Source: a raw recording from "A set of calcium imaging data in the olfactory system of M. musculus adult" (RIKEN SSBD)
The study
In vivo two-photon GCaMP imaging of the adult mouse olfactory system, from sensory neurons to mitral/tufted cells, comparing activity during nasal airflow (natural breathing, artificial sniffing or continuous flow) and during odors at several dilutions.

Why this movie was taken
It is one recording of many, not chosen for what it shows, and may be uneventful. It films mitral/tufted cells of the olfactory bulb (dendrites in glomeruli, inferred), with valeraldehyde 1:10000 and continuous airflow instead of sniff pulses (both inferred from file labels; the odor itself may be pulsed). A companion recording uses periodic airflow. Both panels show the same 509 x 24 µm strip (0.66 µm per pixel, enlarged 3x). Top: gray GCaMP fluorescence (variant not recorded). Bottom: dF/F against the mean of 41-46 s, blurred by 4 µm: black no change, red +30%, yellow +80%, white +150% or more, blue -25%, cyan -50%. 188 frames, 0.106 s apart, each the mean of 3 scans, cover 41.0-60.8 s of a 315 s recording. Stimulus times are not recorded; the first of six odor presentations is put at about 48 s, inferred from sampled trials of the series. There is no motion, bleaching or detector-offset correction and no breathing trace.

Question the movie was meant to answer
Does fluorescence in the strip change around the inferred odor time under continuous airflow, and if so where, when and in which direction?

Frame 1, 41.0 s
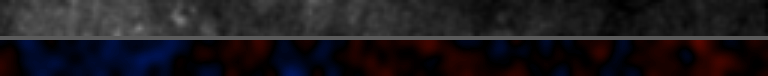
Mitral and tufted cells, the output neurons of the olfactory bulb, are being watched before the expected odor, in what is probably neuropil where their dendrites branch within glomeruli. In the mouse, sensory neurons carrying the same odorant receptor converge on a glomerulus and release glutamate onto these dendrites. Depolarization then admits calcium, which GCaMP reports, while periglomerular and granule cells inhibit the output neurons, so an odor can either raise or lower their calcium. Sniffing normally delivers odor in pulses, and sensory neurons also respond to airflow itself. Continuous flow should remove that imposed rhythm, so the test is whether dilute valeraldehyde still recruits, or suppresses, particular dendrites.

For now the tissue looks close to rest. GCaMP is brightest along one end of the strip and fades toward the other, which may reflect denser labelled neuropil, higher resting calcium or better focus. A few small bright spots, some about 10 µm across and lying just outside the bright neuropil, could be tufted cell somata at a glomerular border. The bright end sits about 4% below its 41–46 s mean, while patches elsewhere sit slightly above. These weak, mixed deviations fit ongoing activity or small tissue movement; in the dim part, uncorrected detector offset tends to shrink dF/F. One frame cannot separate these, and nothing here resembles a glomerulus-wide odor response.

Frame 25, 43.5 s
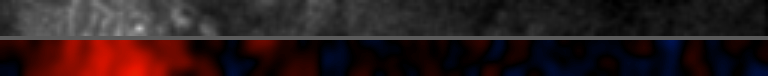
The mitral/tufted dendrites at the bright end fire together, probably as a spontaneous or airflow-driven burst, since the odor is not expected until about 48 s. Between 43.1 and 43.5 s their GCaMP signal climbs from slightly below the mean to about 17% above it averaged over roughly 110 µm, with a core of 25–30%, and fine branching processes stand out. The core, about 80 µm wide, is in the range of a single glomerulus. A weaker rise of about 8% in the same tissue at 41.7 s was gone by 42.2 s. The rest of the strip stays near baseline and the neighbouring bright spots hold their position to within about 0.2 µm, so calcium entry is likelier than movement, though a local focus shift remains possible.

Glomeruli elsewhere show such shared bursts when external tufted cells and sensory input excite the whole dendritic tuft. Respiration or mechanosensory drive could be the trigger, but no breathing trace tests this. Under periodic airflow the same tissue swings with every 0.6 s air pulse; here no such rhythm is present, so a single isolated burst fits ongoing activity better than pulsed drive.

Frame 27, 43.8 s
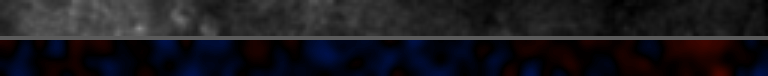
The burst in the bright-end dendrites collapses: their average signal falls from 17% above the mean to about half that within one frame, and is back at or slightly below the mean by 43.8 s. If this was calcium, voltage-gated entry stopped and pumps and exchangers cleared the ion, perhaps helped by periglomerular inhibition.

That fall, about 0.2 s, is quick but possible for a fast indicator: GCaMP6f is reported to decay in about 150 ms in cortical neurons in vivo (PMC7378796), and under periodic airflow this same tissue drops 30–40 percentage points within 0.3 s on every cycle. Speed alone therefore does not argue for movement. The fine processes that stood out at 43.5 s also fade back into the neuropil as the signal drops. They would do so if they slipped out of focus, but also if they were the processes that had filled with calcium, so a local focus shift remains possible without being required.

A small patch near the dim end rises weakly over the last two frames, within its usual fluctuation.

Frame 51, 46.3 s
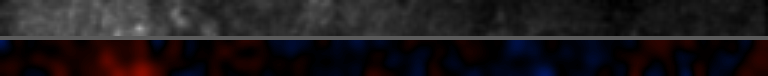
The mitral/tufted dendrites at the bright end fluctuate within a few percent of their mean for about two seconds, then brighten weakly again before the expected odor. Between 45.9 and 46.3 s, their GCaMP signal goes from about 4% below the mean to about 4% above it, reaching 10–18% only around the small bright spots, a patch about 40 µm wide. Tissue farther along the strip does not join in, although the middle territory had its own brief rises of about 6% at 44.5 and 45.6 s, the second while the bright end was low.

The bright end has now risen at 41.7, 43.5 and 46.3 s, each time by a different amount and after a different interval, which suggests spontaneous or airflow-driven bursting rather than a steady rhythm, although slow breathing movement is not excluded. The bright spots also sharpen as they brighten, so calcium entry in those structures and a local focus shift remain hard to separate.

The shallow dips between rises need not mean inhibition, because they are no larger than the ordinary fluctuation here. The dim end rises about 5% at 45.5 s but is back by 45.7 s, too brief to call a response.

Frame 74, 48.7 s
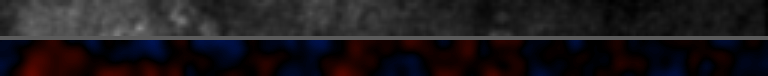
A second group of mitral/tufted dendrites, midway along the strip, takes its turn before the expected odor. At 46.7 s GCaMP there averages about 9% above the mean, with spots near 18%, across roughly 90–110 µm, a patch in the range of one glomerulus with fairly clear edges. It is gone within about 0.2 s. Meanwhile the bright end swings from about 6% above to 9% below the mean between 46.4 and 46.6 s. Such speed is within reach of a fast GCaMP and does not by itself point to movement.

The two territories then exchange weaker signs: bright end up and middle down at 47.8 s, the reverse at 48.3 s. Separate glomeruli bursting independently, or suppressing each other through periglomerular and short-axon cell circuits, could do this, as could tissue rocking through focus. Over the whole time before the odor, however, the two show no reliable opposition, which favours independent activity over mutual suppression or a simple tilt.

By 48.7 s only weak, patchy deviations remain. No sustained odor response has appeared, though the odor time is only inferred.

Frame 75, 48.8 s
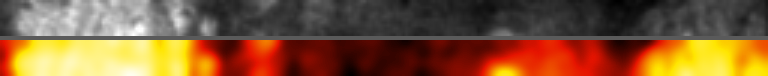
Mitral/tufted dendrites in at least two separate territories are abruptly driven hard, probably by valeraldehyde reaching the nose. Within one frame, about 0.1 s, GCaMP at the bright end goes from near baseline to roughly 100–150% above it across about 120 µm, and the dim end reaches about 80–100% over at least 80 µm. Territory beside the dim end rises about 30–50%, with one small hotter spot, possibly a dendrite or soma.

The middle, including the patch that brightened at 46.7 s, gains little. That selectivity is expected if only some glomeruli receive axons whose receptors bind this odor; the weak middle signal may be out-of-focus light. Nothing is suppressed yet.

The change is several times larger than the earlier swings and hits both ends together, so calcium entry now clearly beats focus shift. So fast a rise suggests synchronous sensory glutamate release, perhaps amplified by external tufted cells. Timing fits the inferred odor, but persistence is untested.

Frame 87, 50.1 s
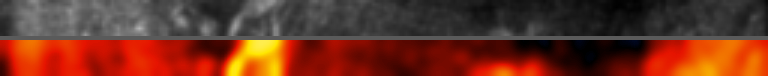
Valeraldehyde, if that is the trigger, now recruits mitral/tufted dendrites nearly everywhere in the strip, in two bursts. By 49.0 s GCaMP exceeds +150% across the bright end and in part of the dim end. The middle glomerulus-sized territory follows about 0.1 s behind, passes +100% at 49.2 s, and so is truly recruited rather than lit by out-of-focus light.

Activity sags together at about 49.4 s, then peaks again at about 49.7 s. The middle keeps its lag: it bottoms at 49.5 s, still about 30% above its mean, as the dim end is already recovering, then peaks again at 49.8 s at about +85%. The territories therefore share one rhythm with different delays and depths, as expected if they receive a common, pulsed drive through receptors of different sensitivity. The roughly 0.6 s spacing could reflect odor arriving in two pulses, or intrinsic bursting checked by inhibition; no rhythm of that period was visible beforehand.

By 50.1 s the bright end has fallen to about +30% and the middle to +15%, yet a branching process beside the bright end, probably a dendrite, stays sharp and near +80–100%. It also rose more slowly and was strongest in the second burst. Ongoing firing or slower calcium clearance in a thicker branch could explain this. No clear suppression appears.

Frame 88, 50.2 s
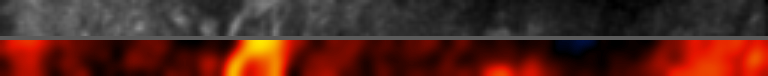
The odor-driven burst in the bright-end tuft is ending. Most of this neuropil falls from about 30% above its mean to about 5–15% in one frame, while its extreme edge holds near +20–25%. Sensory and external tufted drive has probably paused, perhaps aided by presynaptic and periglomerular inhibition, while pumps and exchangers clear calcium.

The neighbouring branching process declines far less, losing about a fifth to stay near +70–80%. With it sharp and the bright spots in place, a strip-wide focus or brightness change explains the drop poorly. Thin tuft branches, with more membrane per volume, probably clear calcium faster than this thicker process, unless its cell is still firing.

The dim end recedes more gently, to about +30–35%, and one small middle spot persists. A small area of dim tissue between them dips slightly below baseline, too weakly to call suppression. If the 0.6 s bursting continues, another rise is due near 50.3 s.

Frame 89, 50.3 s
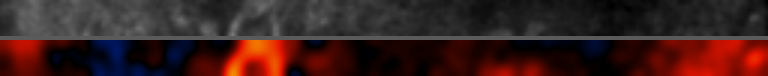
The bright-end mitral/tufted tuft has spent its burst and now undershoots. Within one frame, its neuropil goes from about 5–15% above the mean to around zero, with patches roughly 10% below, while the extreme edge keeps about +15%. Sensory drive has probably paused, and periglomerular inhibition or afterhyperpolarization may be holding calcium entry down. This end's earlier bursts raised its baseline by only about 1%, so they do not explain the dip, but patches this shallow occurred before the odor too, and I would not call it suppression yet.

The neighbouring branching process, still sharp, now falls too, from about +70–80% to about +50–60%. That favours slow calcium clearance in a thicker branch over continued strong firing, the alternative I left open. The dim end and the small middle spot also ease, to about +20%, so the decline is shared but its pace differs by territory, which suits a common loss of drive better than one uniform focus shift. No new burst has begun.

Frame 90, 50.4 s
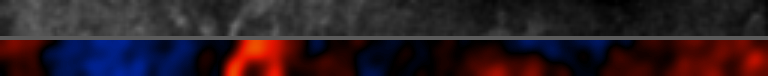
The bright-end mitral/tufted tuft sinks into a shared undershoot. The scattered dips of 50.3 s merge across roughly 100 µm, about one glomerulus, at some 7–13% below the mean, and the positive extreme edge also shrinks to under +10%. Calcium entry has probably stopped throughout this tuft, through lost sensory drive, periglomerular inhibition or afterhyperpolarization after strong firing. The glomerulus-wide spread makes a coordinated pause likelier than noise, but true suppression is still unproven: the tuft's fine texture softens, so a local focus change could add to the dip.

The neighbouring branching process eases only to about +40%, in keeping with slow clearance. The dim end drifts down to about +10–15%, and faint dips appear in the dim tissue beside the middle spot, too weak to interpret.

The rise that a 0.6 s rhythm would have brought near 50.3 s has not begun, so the bursting looks like two events rather than a continuing rhythm, though a slightly late burst is possible.

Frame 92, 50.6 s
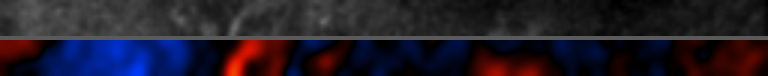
The bright-end mitral/tufted tuft sinks further below its mean, now about 10–17% and locally near 25%, across the same glomerulus-sized stretch. Reduced calcium entry after the burst seems likely, through weakened sensory release, periglomerular inhibition or afterhyperpolarization. Weakened release has some support from other work: where glutamate and calcium were imaged together in single glomeruli, suppressed mitral/tufted calcium almost always came with suppressed glutamate input (PMC8059884). The neighbouring curved process stays sharp and texture in the middle of the strip is unchanged, which argues against a strip-wide focus change, though local movement could still contribute.

That process now shows unequal recovery. Its curved limb holds near +40%, while the limb farther from the bright end falls from roughly +25% to about +10%. They may be separate dendrites, or branches that clear calcium at different rates; weak continued firing in the curved one is possible again.

The dim end eases to about +5%, and the small middle spot persists near +20%. No new burst has come about 1 s after the last peak, so the two bursts have not continued as a rhythm.

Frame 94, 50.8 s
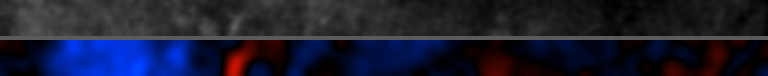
The mitral/tufted population keeps winding down, while the bright-end tuft stays suppressed. Its GCaMP slips slowly, to about 15–23% below the mean, across the same glomerulus-sized stretch, and the extreme edge loses its excess. Sustained periglomerular inhibition or weakened sensory release could hold calcium entry down for this long. An odor-evoked rise in blood volume could also absorb some light, but probably only a little.

The neighbouring curved process now decays unevenly along its length: the part farther from the bright end drops to about +10%, while the nearer stretch keeps about +30%. This steady loss again favours slow clearance over the continued firing I had revived, with perhaps a thicker or better-focused segment lasting longest. The small middle spot eases from about +20% to +10%, and the dim end is close to baseline.

Weak dips of 5–7% now join up through the middle. The middle keeps its fine texture while the bright tuft loses about half of its own, so no strip-wide focus drift explains both; a local one at the bright end is still possible. No burst has come 1.2 s after the last peak.

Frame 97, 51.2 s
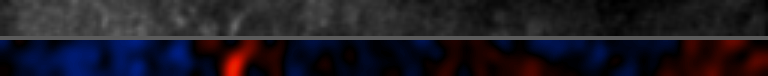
The bright-end mitral/tufted tuft is coming out of its undershoot. Its GCaMP climbs steadily over 0.3 s, from about 15–23% below the mean to about 5–9%, across most of the same glomerulus-sized stretch. As periglomerular inhibition or afterhyperpolarization fades, or sensory release recovers, resting calcium entry probably resumes. The gradual, one-directional return differs from the abrupt odor burst, so this looks like relaxation toward rest rather than new excitation. Fine texture in the tuft recovers along with it, as it would if the thin processes were refilling with calcium, or if a local focus shift had deepened the dip and were now reversing.

The neighbouring curved process stops decaying, holding near +30–35% after a small regain. Slow clearance alone, which I favoured at 50.8 s, should have continued downward; weak persistent firing or better focus is needed too.

The shallow middle dips mostly fade, and the dim end lifts slightly, to about +5%, too weak to call a second burst.

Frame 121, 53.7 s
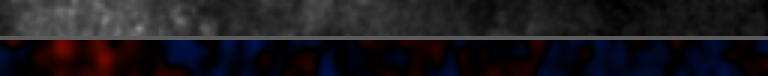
The mitral/tufted population finishes its odor response and returns to the small fluctuations seen before it, with two slow remnants. The bright-end tuft touches its mean at 51.4 s, slips about 5% below, locally 10%, until 51.7 s, and is slightly above the mean by 51.9 s. The clear undershoot therefore lasted about 0.9 s, with a shallow remainder, consistent with a temporary loss of sensory drive or fading periglomerular inhibition.

The curved process falls from about +25% to +11% by 51.6 s but does not simply decay. It rises again to about +20% at 51.7 s and to about 10–15% at 52.1–52.3 and 53.2–53.4 s, reaching baseline only by about 53.6 s. Slow calcium clearance alone would not climb back, so weak repeated firing is likely, though its slight movement through focus could mimic this. The dim end also brightens a second time, by about 5–8% from 51.3 to 52.6 s before fading. That is small but several times its usual fluctuation, and may be a weak late response or rebound.

At 52.8–52.9 s the bright end and middle dip together by about 5–8%, then rebound by 53.3 s. Fine texture softens and returns in both, which allows small tissue movement, though a shared pause in input is possible. Patches near +15% remain at 53.7 s, no larger than pre-odor activity and no second strong odor response.

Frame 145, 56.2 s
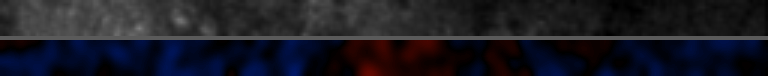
The mitral/tufted population stays in its post-odor resting state, with weak, brief fluctuations in single territories. The bright-end tuft dips about 8% at 53.9 s, rises about 7% at 54.4 s, its largest rise since the odor, and is near its mean at 54.6 s. It then lies mostly 3–8% below, at 55.0–55.2, 55.5 and 55.8 s, returning almost to the mean in between. The middle territory dips about 5% at 55.4 s and flickers upward twice, by about 4% at 55.8 s and 3–6% at 56.3 s across some 60–80 µm, falling below its mean at 56.1–56.2 s between them. It overlaps the tissue that brightened more strongly at 46.7 s.

These flickers may be small spontaneous bursts in one glomerulus, but they last only one or two frames and are close to the ordinary fluctuation. Their pairing with bright-end dips is not consistent enough to show lateral inhibition; independent bursting is the simpler reading. The bright spots stay in place and fairly sharp at 55.8 s, so gross defocus is unlikely.

The dim end's rise of about 5% near 54.1 s is gone by 54.6 s. With no renewed recruitment across the strip, the strong odor-time response remains a single event of about 1.5 s.

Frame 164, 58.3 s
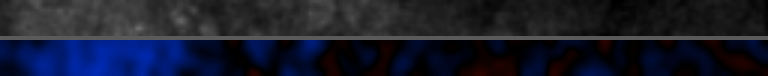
The mitral/tufted tuft at the bright end now drops repeatedly below its mean, without any strong burst beforehand. Its GCaMP falls about 8–10% at 56.5–56.6 and 57.3 s, with a brief rise of 4% at 57.1 s between them, returns to near the mean by 57.6 s, then sinks about 13–15% across roughly 105 µm by 58.3 s. Brief pauses in airflow-driven or spontaneous firing, perhaps imposed by periglomerular inhibition, could lower resting calcium this way. Fine texture in the tuft softens in the deeper dips, and the bright spots somewhat less, while the middle of the strip keeps its texture. A strip-wide focus change is therefore unlikely, but small axial movement limited to this end is still possible.

The dip at 58.3 s approaches the post-odor undershoot in depth, so depth alone no longer marks that undershoot as odor-evoked; its duration, about 0.9 s against 0.2–0.3 s here, is the better evidence.

The middle territory dips at 56.6 s, rises briefly by about 4% at 56.9 s, then dips 5–7% at 57.5–57.8 s as the bright end recovers. Because both had dipped together at 56.6 s, strict mutual inhibition fits poorly. No second odor response appears.

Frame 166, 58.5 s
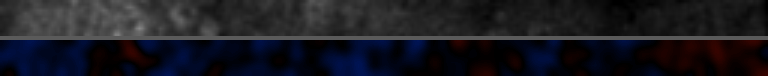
The mitral/tufted tuft at the bright end leaves its dip almost at once: its GCaMP climbs from about 13% below the mean to about 6% below within one frame, and by 58.5 s it is patchy and only about 2% below, with one small area up to 7% above the mean. Resumed firing could admit calcium this quickly. The bright spots sharpen as the signal returns, and one at the edge of the strip, barely visible at 58.3 s, becomes distinct. That would follow if these structures were themselves refilling with calcium, or if tissue slipped back into focus; sideways movement is unlikely, since the pattern shifts by no more than about 0.2 µm. With no burst before it and a return this abrupt, the dip differs from the sustained undershoot after the odor.

The dim end lifts by about 2–3% on average, locally 8%, while the middle stays slightly low. This is within its ordinary fluctuation and is not a second odor response.

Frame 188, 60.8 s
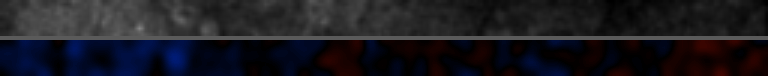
The mitral/tufted population ends the movie at rest, with weak fluctuations and no second odor response. The bright-end tuft stays slightly below its mean, dipping about 9% at 59.4 s and 7% at 60.4 s and almost reaching the mean at 59.7 and 60.0 s. A bright spot dims and sharpens with it, so local tissue movement and a pause in firing both remain possible. The middle hovers about 2% above its mean at 59.6–59.9 s, then dips 5–6% at 60.1–60.2 s, while the dim end varies by only a few percent, suggesting weak local activity or noise.

Since the odor response, the bright end has shown nothing like its 17% burst of 43.5 s, its largest rise being about 7%, and it sits about 3% below its mean. Lingering inhibition or adaptation could do this, as could bleaching or focus drift.

Under continuous airflow, then, the strip shows one strong, widespread activation near the inferred odor time, followed by a bright-end undershoot; one presentation cannot prove that the odor caused either.

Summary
Mitral/tufted dendrites receive glutamate from olfactory sensory axons, and GCaMP reports the calcium that enters when they depolarize. Local interneurons can limit that entry. Before the expected odor, the bright-end neuropil rose about 17% (core 25–30%) at 43.5 s and about 5% at 46.3–46.4 s, and a middle patch rose about 9% at 46.7 s. These were probably bursts, though local tissue movement is not excluded.

At 48.8 s both ends were driven abruptly. By 49.0 s the bright end exceeded +150%, and the middle followed about 0.1 s later, passing +100% at 49.2 s. Activity sagged at 49.4–49.5 s, peaked again at 49.7–49.8 s in every territory, then declined by about 50.3 s.

The bright end undershot from 50.4 to 51.3 s, reached about −16% (core −23%) at 50.9 s, and after a shallow remainder recovered by 51.9 s. A neighbouring curved process stayed raised, unevenly, until about 53.5 s, and the dim end rose again by 5–8% at 51.3–52.6 s. Afterwards only weak fluctuations remained to 60.8 s. Lost sensory drive, inhibition and calcium clearance could explain the decline, but the movie identifies none of them.

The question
Yes, for timing and place; odor as the cause is probable but not proven. Fluorescence rises clearly near the inferred odor time: 48.7 s is close to baseline, while 48.8–50.1 s shows strong increases at both ends and a slightly later one in the middle. Pre-odor swings and movement cannot account for that size and spread. A companion recording of the same strip under periodic airflow shows the same territories rising at 48.9–49.0 s, again in two large peaks, which supports the odor as the trigger.

A decrease follows at the bright end, at 50.4–51.3 s, but is less certain, because its fine texture fades too and a local focus change may contribute; the middle of the strip keeps its texture, so a strip-wide one is unlikely.

The companion also suggests what continuous airflow changes. With periodic airflow the bright end oscillates at 1.67 Hz with an amplitude of about 17% before the odor and 28% after it; under continuous flow that rhythm is about 2% or less, no more than background fluctuation. This is one pair of recordings.

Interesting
1. The territories share two bursts about 0.6 s apart, but the middle lags by about 0.1 s and sags deeper, to about +30%. In the companion recording the middle responds strongly to odor yet follows airflow weakly (about 6%), whereas the bright end follows both. Glomeruli may differ in odor sensitivity and in how strongly air itself drives them; elsewhere some tufted cells, about 10%, responded to clean air (PMC6597857). Moderately confident of the difference, not of its cause. Test: compare onsets and airflow responses across the six presentations and concentrations, with glomerular borders mapped.

2. The bright end undershoots for about 0.9 s after its burst. This could reflect reduced sensory release, periglomerular inhibition or afterhyperpolarization; in other glomeruli, suppressed mitral/tufted calcium nearly always accompanied suppressed glutamate input (PMC8059884). Low to moderate confidence, since a briefer dip of similar depth occurs at 58.3 s without a burst. Test: image glutamate and calcium together with a calcium-insensitive red marker, then block GABA receptors locally.

3. A curved process, inconspicuous at 48.7 s, rises later than the bright end, peaks in the second burst, and is still near +40% at 50.4 s while the bright-end neuropil is below its mean. It brightens again with odor in the companion recording, so a chance shift into focus is unlikely. It may be a thicker dendrite clearing calcium slowly, but its small repeated rises until 53.4 s suggest that its cell also kept firing weakly. Moderate confidence in the slow response, low in the cause. Test: image it in volume with a structural label, and record that cell's spikes.

